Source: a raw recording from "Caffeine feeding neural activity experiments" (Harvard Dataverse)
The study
Five starved, tethered adult female Drosophila were imaged in 4-min trials before, during and after drinking sucrose alone (one fly) or sucrose with 8 (one fly) or 40 mg/ml caffeine (three flies). Controls are pre-feeding trials and the sucrose-only fly; trials of one fly are repeated measures.

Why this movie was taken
It is one whole post-feeding trial, not chosen for its content, starting 33.5 min after the start of the trial in which this fly was fed 40 mg/ml caffeine + 8 mg/ml sucrose. All neurons express GCaMP6f and tdTomato. Top left: two-photon cross-section of the cervical connective, dorsal up (inferred), with axons as ellipses and paired giant fibres at the dorsal midline; green GCaMP6f (calcium), magenta tdTomato (anatomy); not motion-corrected; 0.48 µm/px across, about 0.5 vertically. Top right: motion-corrected GCaMP dF/F, black 0 or less, blue 40%, red 100%, orange 200%, yellow 300%, white 400% or more; F0 is from this trial's dim frames; residual motion can mimic signal, mainly at edges. Bottom: synchronised side view on an air-supported ball, head right, scale unknown. 243 frames, 0.986 s each (16 scans averaged), 0-239.5 s; steps are not resolved.

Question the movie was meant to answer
Does calcium signal in the connective change during this trial, where and when, and how does it relate to the fly's visible behaviour?

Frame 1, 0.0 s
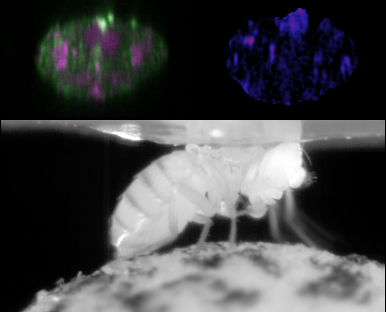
The cervical connective is the fly's neck cable: descending axons carry brain commands to the motor circuits of the ventral nerve cord, and ascending axons return information about limb movement and body state. In cross-section it is a packed bundle, with the two giant fibres, the large axons that drive escape take-off, standing out at the dorsal midline as big profiles rich in tdTomato but poor in GCaMP6f signal. Spikes open voltage-gated calcium channels, so GCaMP reports activity indirectly and, at about one second per frame, only as a smoothed sum. The experiment asks whether a heavy caffeine meal, about half an hour earlier, alters this traffic. Caffeine blocks adenosine receptors and inhibits phosphodiesterases in other preparations, and at high doses can release stored calcium, so a rise need not mean more spiking.

At present the connective is mostly near its baseline, with calcium raised in only a few lateral axon clusters and a dorsal midline patch above the giant fibres, reaching roughly 100% dF/F; the giant fibres themselves show little. The fly stands on the ball with its forelegs blurred by movement while its other visible legs look still, so some of the active axons probably carry foreleg-related signals, though one frame cannot establish that.

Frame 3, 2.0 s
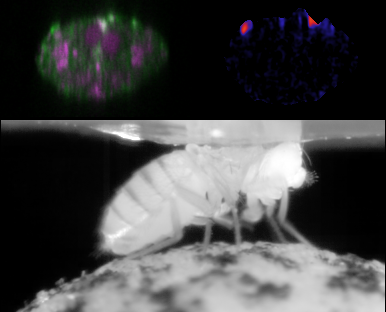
The fly changes posture while most of the connective quiets. The forelegs, still moving at 1 s, come to rest with their tarsi on the ball by 2 s, and the abdomen, previously curled down against the ball, straightens and swings backward and up, its edge blurred as it moves. Over the same interval the scattered lateral signals and the dorsal midline patch fade toward baseline, a decline that fits, but does not prove, some of those axons carrying foreleg-related activity.

Calcium instead rises together in two compact dorsal groups, one dorsolateral and one beside the dorsal midline on the other side, each peaking near 130% dF/F at 2 s. Raw GCaMP roughly doubles at both while tdTomato brightens far less and the rest of the section does not shift, so this is probably real calcium; the straight edge of the medial group is where the analysed tissue ends. These axons could carry abdominal commands, feedback, or a signal linked to stopping; their identity and direction are unknown. The giant fibres show no clear calcium rise, so there is no sign of escape drive.

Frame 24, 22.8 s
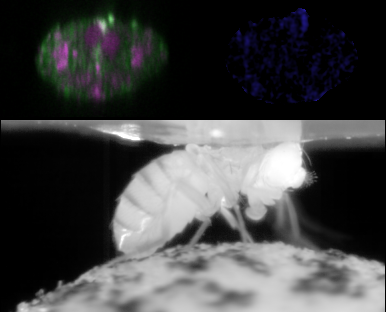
The fly keeps working its forelegs, at times turning the ball, while most of the connective stays near baseline. The forelegs blur in most of this stretch, pause with tarsi on the ball around 15–16 s, then sweep again at 20 and 23 s. Only weak, scattered dF/F accompanies the sweeping, mostly around or below 40%, slightly stronger at the dorsal midline above the giant fibres. This weakens the earlier link between the lateral clusters and foreleg movement, although leg rhythms may be generated largely within the ventral nerve cord, and brief axonal signals could be lost in one-second averages.

The two dorsal groups fire together again near 9 and 15 s, each time for about a second and to roughly 110–140%, once with the forelegs moving and once in the pause, without an obvious abdominal swing. My abdominal-movement reading is therefore doubtful; such tight coupling on the two sides suggests a shared input or a matched bilateral set of axons. By 23 s the abdomen has curled further under the body with neither active. The giant fibres remain quiet, and no sustained, connective-wide rise is visible.

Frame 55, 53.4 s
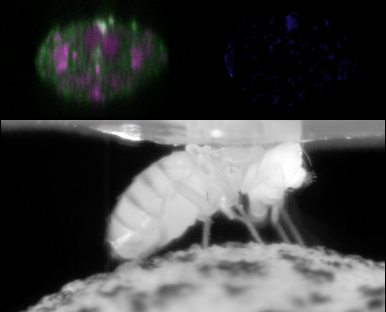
The fly alternates foreleg sweeping with brief stances, and the connective stays near baseline through both. The forelegs sweep at 23–33 s apart from a short pause near 29 s, stand mostly planted at 38 and 44 s, sweep again at 48 s, and are nearly planted by 53 s. During the early sweeps only a narrow dorsal midline strip is raised, around 40% dF/F, and it persists at 38 s when sweeping has largely stopped, so it does not track foreleg movement.

Meanwhile the abdomen extends backward by 38 s. At 48 s its outline blurs and faint streaks behind it suggest a hindleg is moving too, so the fly is probably shifting its whole posture. The paired dorsal groups rise briefly near 29 and 44 s, to about 60–75%, both times with the forelegs planted. Most of their events so far have come in or near a pause, so they may signal stopping or standing rather than movement, although the 9 s event came with the forelegs moving. By 53 s all but a small midline patch has faded. The giant fibres show no clear rise.

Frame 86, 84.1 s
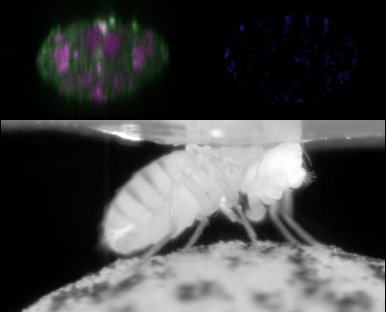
The fly goes from foreleg sweeping that turns the ball to intermittent vigorous movement of several legs, and the dorsal midline axons above the giant fibres sometimes rise with it. Near 58 s the forelegs sweep widely, faint streaks behind the abdomen suggest a hindleg is swinging too, and the abdomen curls down. The midline patch then reaches roughly 40–60% dF/F, with a weaker dorsolateral spot. At 63 s the forelegs still move and the ball still blurs, but no streaks show behind the fly and the connective falls to baseline. The paired dorsal groups flash to about 100% near 71 s during foreleg sweeping, just before a two-second stance, so they are not confined to standing. The midline rises again with hindleg streaks at 74 s, then narrows at 79 s. By 84 s the legs are mostly planted and only weak dorsal specks remain.

With 48 s, this makes three coincidences, so the midline may carry commands or feedback for multi-leg movement, or a shared arousal signal. Its persistence at 38 s argues against a strict link, and body movement could shift the dorsal edge. The giant fibres stay quiet, and no caffeine-like sustained rise appears.

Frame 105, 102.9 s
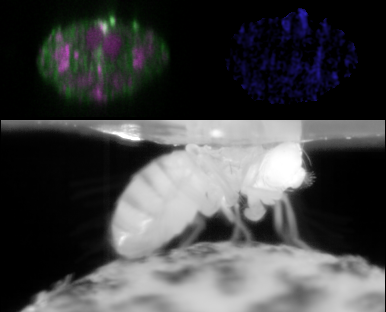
The fly leaves its stance and drives the ball with its legs, but the dorsal midline axons respond unevenly. At 87 s, with the legs mostly planted and the abdomen extended, the paired dorsal groups rise together to about 90–100% dF/F for a single second. Raw GCaMP brightens by half or more in both with little change in tdTomato, favouring axonal calcium over tissue motion, and the timing again falls in a pause.

The pair is then gone; the ball blurs, the forelegs sweep, and from about 89 s faint streaks suggest a hindleg is swinging, yet the midline signal stays weak. This weakens my multi-leg interpretation. Movement eases at 97–100 s without stopping. At 103 s hindleg streaks return with a stronger abdominal curl, and the midline broadens to roughly 40–60%, so abdominal posture may matter more, although the milder curl at 90 s lacked it. Weak signal also spreads across the section; this could reflect shared arousal or a small focus shift. The giant fibres show no distinct rise.

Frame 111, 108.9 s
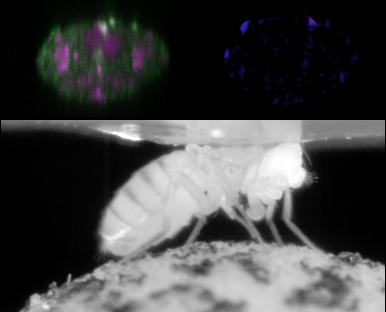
The fly winds down a bout of multi-leg movement into a stance, and the dorsal midline axons quiet before the forelegs do. At 103–105 s the forelegs sweep, hindleg streaks show behind the fly, and the midline stays raised at roughly 40%, broadest at 104 s. By 106 s the near hindleg is visible, folded against the flank and nearly still, the abdomen is extending, and the midline shrinks; at 107 s it is near baseline although the forelegs still sweep and the ball surface blurs. This again favours hindleg movement or abdominal curl over foreleg movement, but a narrow midline signal returns at 108 s with the hindleg still and the abdomen extended, so neither link is strict.

At 109 s all visible legs are planted, the ball looks sharp, and the paired dorsal groups reappear at about 60%, with another spot on the lateral border. Raw GCaMP brightens by roughly 30–50% in the pair, so calcium is likelier than a tissue shift. Descending neurons active at rest have been found close to the giant fibres and at the lateral extremes of the connective (PMC9605690), so some of these could be stance-related axons, but their identity is unknown. The giant fibres stay quiet.

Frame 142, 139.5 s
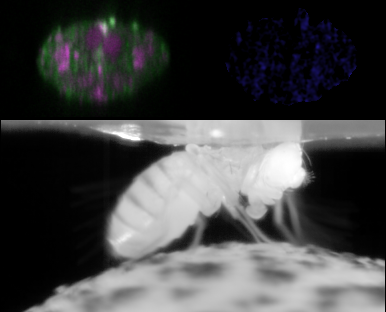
The fly keeps alternating leg-driven movement with brief, incomplete stances, and the dorsal midline axons follow neither hindleg movement nor abdominal curl closely. At 114 s the forelegs sweep, hindleg streaks appear behind the curled abdomen, the ball blurs, and a narrow midline signal reaches roughly 40%. At 119 s a weak midline patch persists without clear hindleg streaks. At 130 s faint streaks return while the midline is near baseline, and by 139 s streaks and a curled abdomen accompany only weak midline signal. A loose arousal-like signal or dorsal-edge motion now fits better than a specific hindleg or abdominal channel.

At 135 s, with the legs largely planted and the abdomen extended, the paired dorsal groups make their largest rise yet, to about 150–160%, and are gone a second later. Raw GCaMP more than doubles in the lateral group and doubles in the medial one while tdTomato changes little, so both are probably calcium in co-active axons. The brief, synchronous rise suggests a discrete event such as a burst of spikes. The extended abdomen at 125 s lacked the pair, so posture alone is insufficient. The giant fibres stay quiet, and no sustained rise develops.

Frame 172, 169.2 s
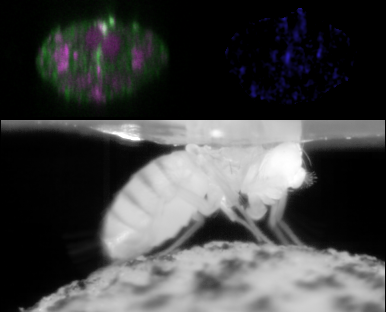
The fly stays in an active, curled posture, stepping and turning the ball, and a deeper midline axon group joins the weak dorsal signal. The abdomen remains curled while the middle legs change position at 144–149 s, and forelegs and hindlegs blur strongly at 154 s. By 169 s the forelegs are nearly planted, with only faint hindleg streaks left.

A narrow strip just ventral to the giant fibres reaches roughly 40% at 144, 159 and 169 s, and from about 150 s its raw GCaMP runs a tenth or so above its earlier level without a matching tdTomato change. Being inside the tissue, it is less exposed to edge motion, so real axonal calcium is likely. It is weak at 154 s despite vigorous movement, so it does not simply track leg speed. At 164 s a broader dorsal midline and diffuse rise fits arousal or a focus shift, and fades by 169 s.

The paired dorsal groups fire briefly near 148 and 166 s, to about 80–120%, while the forelegs sweep and, at 166 s, the hindlegs swing behind a curled abdomen. Neither abdominal extension nor stance is therefore required. The giant fibres remain quiet.

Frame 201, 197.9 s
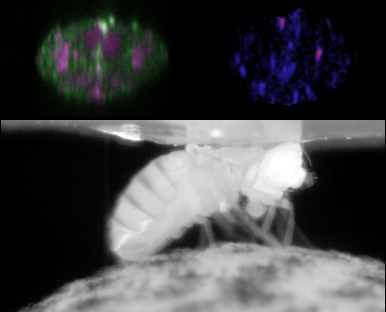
The fly swings its hindlegs on and off until about 183 s, then moves mainly its forelegs, then steps with several legs, while connective calcium becomes patchier and stronger. By 188–193 s a hindleg lies along the flank while the forelegs keep sweeping. Even so, the dorsal midline broadens at 193 s, further weakening its link to hindleg movement. The paired dorsal groups rise together at 182–183 s, their longest event of this stretch, during the hindleg swinging. At 198 s several legs and the ball blur, and weak signal, mostly around 40%, spreads into axons near and below the midline; this could reflect walking-related traffic or arousal.

Inside one lateral tract, a small axon group recurs throughout, reaching about 100% at 188 and 198 s. Its raw GCaMP stands about a fifth above its earlier level and about a third above by 198 s, while tdTomato barely changes, so its calcium is rising slowly through stepping and pauses alike. A spot on the dorsal border at 193–198 s brightens in the same way, so calcium is likely there too. A few axon groups are thus climbing over tens of seconds without following the legs. The giant fibres show no distinct rise.

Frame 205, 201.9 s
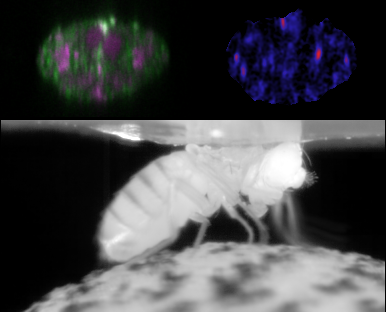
The fly brings its stepping bout toward a partial stance while the forelegs keep working. Several legs and the ball still blur at 198 s and again at 201 s; the abdomen then extends backward, and by 202 s the middle and hind legs look planted, the ball is sharp, and only the forelegs sweep, leaving streaks ahead of the head.

The patch below the midline thins as stepping ends, but weak signal, mostly below 40%, spreads across the connective at 202 s, joined by spots on both lateral borders. Calcium broadening as most legs stop weakens my walking-traffic reading. Raw GCaMP in the outer flanks is nearly a fifth above its earlier level by 202 s with almost no tdTomato change, so this is more probably a small, widespread calcium rise than a focus shift. Foreleg commands, arousal or a slow change in axonal excitability could each produce it. The interior lateral group dims around 200–201 s and recovers to about 100% by 202 s, so it does not simply follow stepping vigour. The dorsal border spot persists throughout. The giant fibres show no distinct rise.

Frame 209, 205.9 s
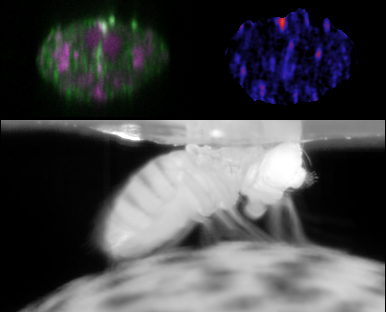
The fly resumes multi-leg stepping, and axons along the midline below the giant fibres rise modestly. The middle legs start moving by 203 s; leg and ball blur grow at 204 s, ease at 205 s, and return at 206 s. The abdomen swings back and up by 204–205 s, then curls down again with a blurred edge. By 206 s the midline strip is clearer, mostly near 40%, and its raw GCaMP is about a quarter above its level in the first minutes. Walking-related traffic thus regains some support, but arousal remains possible, and the strip stays weak during the stepping at 204 s.

The interior lateral group holds near 100% through 204 s, then dims despite continued stepping, so it is again not simply tied to leg vigour. The dorsal border spot, a different structure from the paired groups, enlarges and passes 100% through both abdominal postures. Its raw GCaMP is now about half as bright again as earlier, with little tdTomato change, so most of this is calcium. A weaker dorsolateral spot appears by 206 s, and raw GCaMP brightens there too. The slow climb in a few axon groups therefore continues across changing behaviour. The giant fibres show no distinct rise.

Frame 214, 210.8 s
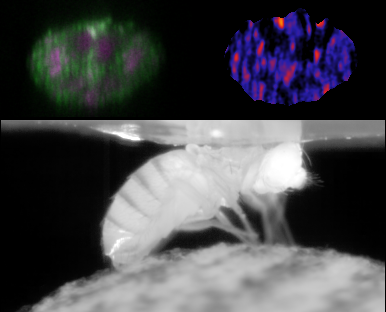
The fly breaks its stepping into short pauses, then curls and sweeps its forelegs again. Most legs are planted at 207 s, and the abdomen swings back at 208 s. A middle leg steps at 209 s as the abdomen curls, and the legs nearly settle at 210 s. At 211 s the forelegs blur beneath the head, the abdomen curls further, and the mouthparts, which had hung below the head, are drawn up.

The midline strip below the giant fibres stays raised, near 30% on average, through the 207 s pause and the steps that follow, so its link to walking stays loose.

At 211 s calcium begins to rise in many axon groups at once, most clearly in the flanks, where dF/F averages about 30% and small spots reach 100%. The connective has also moved about 4 µm sideways, and both GCaMP and tdTomato smear, which distorts the borders. Yet raw GCaMP brightens by about a quarter in the flanks while tdTomato there dims or barely changes, so displacement alone cannot explain it. A shared calcium rise is starting together with a whole-body posture change; which leads is not resolved. The giant fibres show no clear rise in dF/F.

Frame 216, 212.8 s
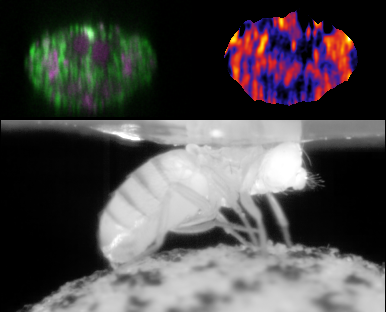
The fly settles into a stance while calcium climbs across much of the connective, so the rise outlasts the movement that preceded it. By 212 s the visible legs, including a hindleg against the flank, look almost still and the ball is sharp; by 213 s the abdomen has lifted slightly. Yet dF/F averages about 100% in the lateral axons of both sides by 213 s, with dorsolateral spots at 200–300%, while the ventral midline stays near 20% and the giant fibres near 35%.

Raw GCaMP nearly doubles in the outer flanks with only about a tenth more tdTomato, and the smear has gone. The connective remains displaced by about 5 µm, so the flanks' lead may be exaggerated, especially at the borders, but displacement cannot produce most of the rise.

Such broad, bilateral recruitment during stillness fits a shared process better than a leg command: collective firing, altered arousal or caffeine-promoted release of stored calcium. This movie cannot separate these, and two seconds cannot establish a sustained response.

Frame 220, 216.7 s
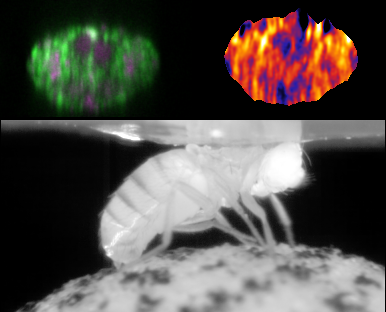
The fly holds an almost motionless stance while calcium keeps climbing and spreads from the flanks into most of the connective. The rise is gradual to 216 s, then steepens: by 217 s the section averages about 120% dF/F, over half of it passes 100%, and dorsolateral axons reach 200–300%, leaving a small ventral midline patch lowest, near 45%. Raw GCaMP brightens in the interior too, without matching tdTomato brightening, so the displacement since 211 s, which is no longer growing, cannot explain it.

The legs shift only slightly, the abdomen changes posture slowly, and an antenna appears to move, too little movement for ordinary walking traffic. With about five seconds of growth, slow GCaMP decay from the 211 s movement is also unlikely. Shared firing across many axons, or caffeine-promoted calcium entry or store release, fits better; stillness might mean disrupted motor output, but this is a guess. The giant fibres still lag the flanks, but their region has climbed from about 35% to 90% in four seconds, part of which could be light from brighter neighbours over a dim baseline.

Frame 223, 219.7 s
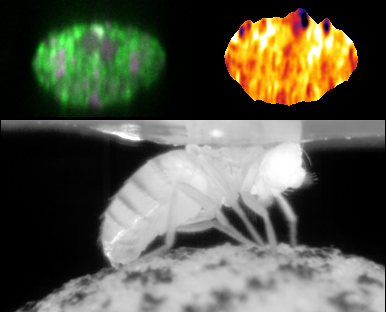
The calcium rise accelerates and becomes connective-wide. Between 217 and 220 s the section average nearly doubles, to about 220% dF/F; most axons read 200–300%, dorsolateral spots on both sides reach about 400%, and the ventral midline, at 45% three seconds earlier, climbs to about 180%. Raw GCaMP brightens throughout and blurs the gaps between axons; tdTomato changes much less, and the connective is drifting back toward its earlier place, so motion cannot explain it.

The giant fibres no longer stand apart: their region jumps from about 90% to 240–290%, matching or passing the flanks, and raw GCaMP in their profiles triples. Neighbouring light over a dim baseline could contribute, but a rise this steep suggests their own calcium is rising, and no escape follows.

The legs and ball barely move; only the mouthparts push out and draw back. Recruitment from flanks to midline, unmatched by leg movement, is unlikely to be motor commands. It may be mass depolarisation: spreading depolarisation in insects brings surges of extracellular potassium and intracellular calcium (PMC10683553) and travels at about 30 µm/s in locust (PMC5579280). Caffeine-driven calcium release remains equally possible.

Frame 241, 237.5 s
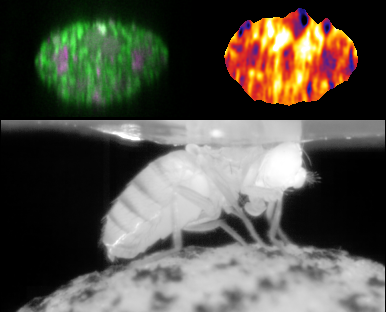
The connective-wide calcium surge peaks near 224–225 s and begins to subside, so it behaves as a transient. At the peak over half of the section reads at or above the 400% display limit and raw GCaMP fills the gaps between axons. The fall, visible by 229 s, takes the lateral axons first: their dF/F halves by about 232 s and averages near 120% by 238 s, while columns beside the midline hold about 250%. A narrow strip on the midline itself, which peaked lower, also clears early. Regions reach their maximum almost together but clear at different rates, so regional calcium handling explains the pattern at least as well as a wave passing from edge to centre.

The giant fibres' region stays highest, near 300–350% at 238 s, and their raw GCaMP is now as bright as or brighter than neighbouring tracts. Stray light from dimmer neighbours cannot do this, so giant-fibre calcium is probably real, yet no take-off follows.

The fly repeatedly pushes out and withdraws its mouthparts around the peak, leaving them extended by about 230 s, and then draws its forelegs slowly into a new posture; the ball barely turns. Spreading depolarisation with ionic recovery, or caffeine-driven store release and reuptake, both fit; recovery remains incomplete.

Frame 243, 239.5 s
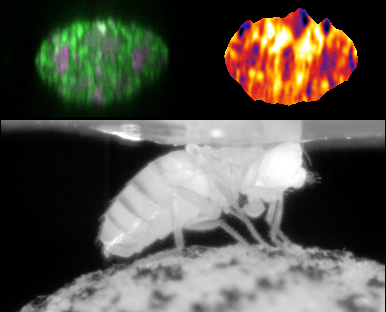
The connective keeps clearing calcium slowly as the trial ends. Over these two seconds dF/F slips a little further in the lateral and ventral axons, many of the lateral ones now near 100%, and raw GCaMP dims slightly there. The two dorsal patches at the giant fibres' positions still average about 280–350%, with parts near the 400% limit. Slower clearance in these wide axons, with little membrane per volume, could explain their lag, although their dim baseline inflates dF/F.

The fly lifts and extends its abdomen gradually while its legs stay planted. Slow posture control therefore continues, but walking does not resume before recording stops.

Overall, signals stayed weak and patchy until about 211 s, apart from brief flashes in a pair of dorsal axon groups and a slow climb in a few groups from about 165 s; then a broad surge spread from flanks to midline during near-stillness. That separation argues against ordinary motor traffic. Spreading depolarisation or caffeine-driven store release remain candidates, but one trial without voltage or potassium measurements cannot choose between them or prove caffeine the cause.

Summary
The cervical connective carries descending motor commands and ascending feedback between the brain and ventral nerve cord; GCaMP6f reports calcium in its axons as a smoothed, indirect measure of activity. From 0 to about 210 s the fly alternated foreleg sweeps, multi-leg stepping and brief stances, while axonal calcium averaged below 20% dF/F. Two dorsal axon groups flashed together about a dozen times, for one to two seconds each, and from about 165 s a few axon groups climbed slowly. At 211 s, as the fly swept its forelegs, curled its abdomen and withdrew its mouthparts, calcium began rising in the flanks; the fly then almost stopped moving. The section averaged about 120% by 217 s and 220% by 220 s, when the ventral midline and giant fibres had joined, and over half of it met the 400% display limit at 224–226 s. The lateral axons halved by about 232 s, but the giant-fibre region was still high at 239.5 s. Such coordinated recruitment suggests a shared disturbance, possibly spreading depolarisation or calcium-store release, more than ordinary motor traffic.

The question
Partly answered. Calcium clearly changes late in the trial, across nearly the whole connective, first in the flanks and then at the midline. Raw GCaMP rises about four- to sixfold in most of the section, far more than tdTomato. The connective was displaced by about 5 µm from 211 to 217 s, but the rise continued as it drifted back, so motion cannot explain most of it; values at the borders remain uncertain. The relation to behaviour is mainly a dissociation: vigorous stepping at 198 s accompanied weak signal, whereas the surge grew with the legs planted, with only slow posture changes and repeated mouthpart extension. Earlier stances lasted at most a few seconds; this one lasted over 25 s, to the end of recording, so the surge may have suppressed walking, but this is not shown. Trials of the sucrose-only fly (24 and 41 min) and of the low-caffeine fly (during feeding and at 35 min) contain nothing comparable, their averages staying near 50% or below. These are different flies, and without this fly's pre-feeding record the surge cannot be assigned to caffeine.

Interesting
1. The flanks rose first and cleared early, yet all regions peaked within about a second of each other. This could be a disturbance entering from the edge, perhaps where ions or caffeine cross the blood–brain barrier, or regional differences in calcium entry and clearance. I am confident of the order, unsure of the cause. Spreading depolarisation favours neuropil over fibre tracts in vertebrates (PMC12540463), so imaging the ventral nerve cord with voltage and extracellular potassium recordings, and blocking ryanodine receptors, would test this.

2. The giant-fibre region joined late, rose steeply and stayed high, ending as bright as or brighter than neighbouring tracts in raw GCaMP, yet no escape followed. Calcium may have risen without effective spikes, perhaps through depolarisation block. I am fairly sure the calcium is real, though a dim baseline inflates dF/F. GCaMP expressed only in giant fibres, with recordings from their motor targets, would tell.

3. Before the surge, two dorsal groups on opposite sides of the midline flashed in near-perfect synchrony, often in pauses but also during stepping, and separate lateral, midline and dorsal-border groups crept upward for about 45 s. The creep may be growing excitability that leads to the surge, or coincidence. I am confident both are calcium, because tdTomato changes little; their meaning is a guess. Cell-specific labels and more trials with and without a surge would show whether the creep predicts it.

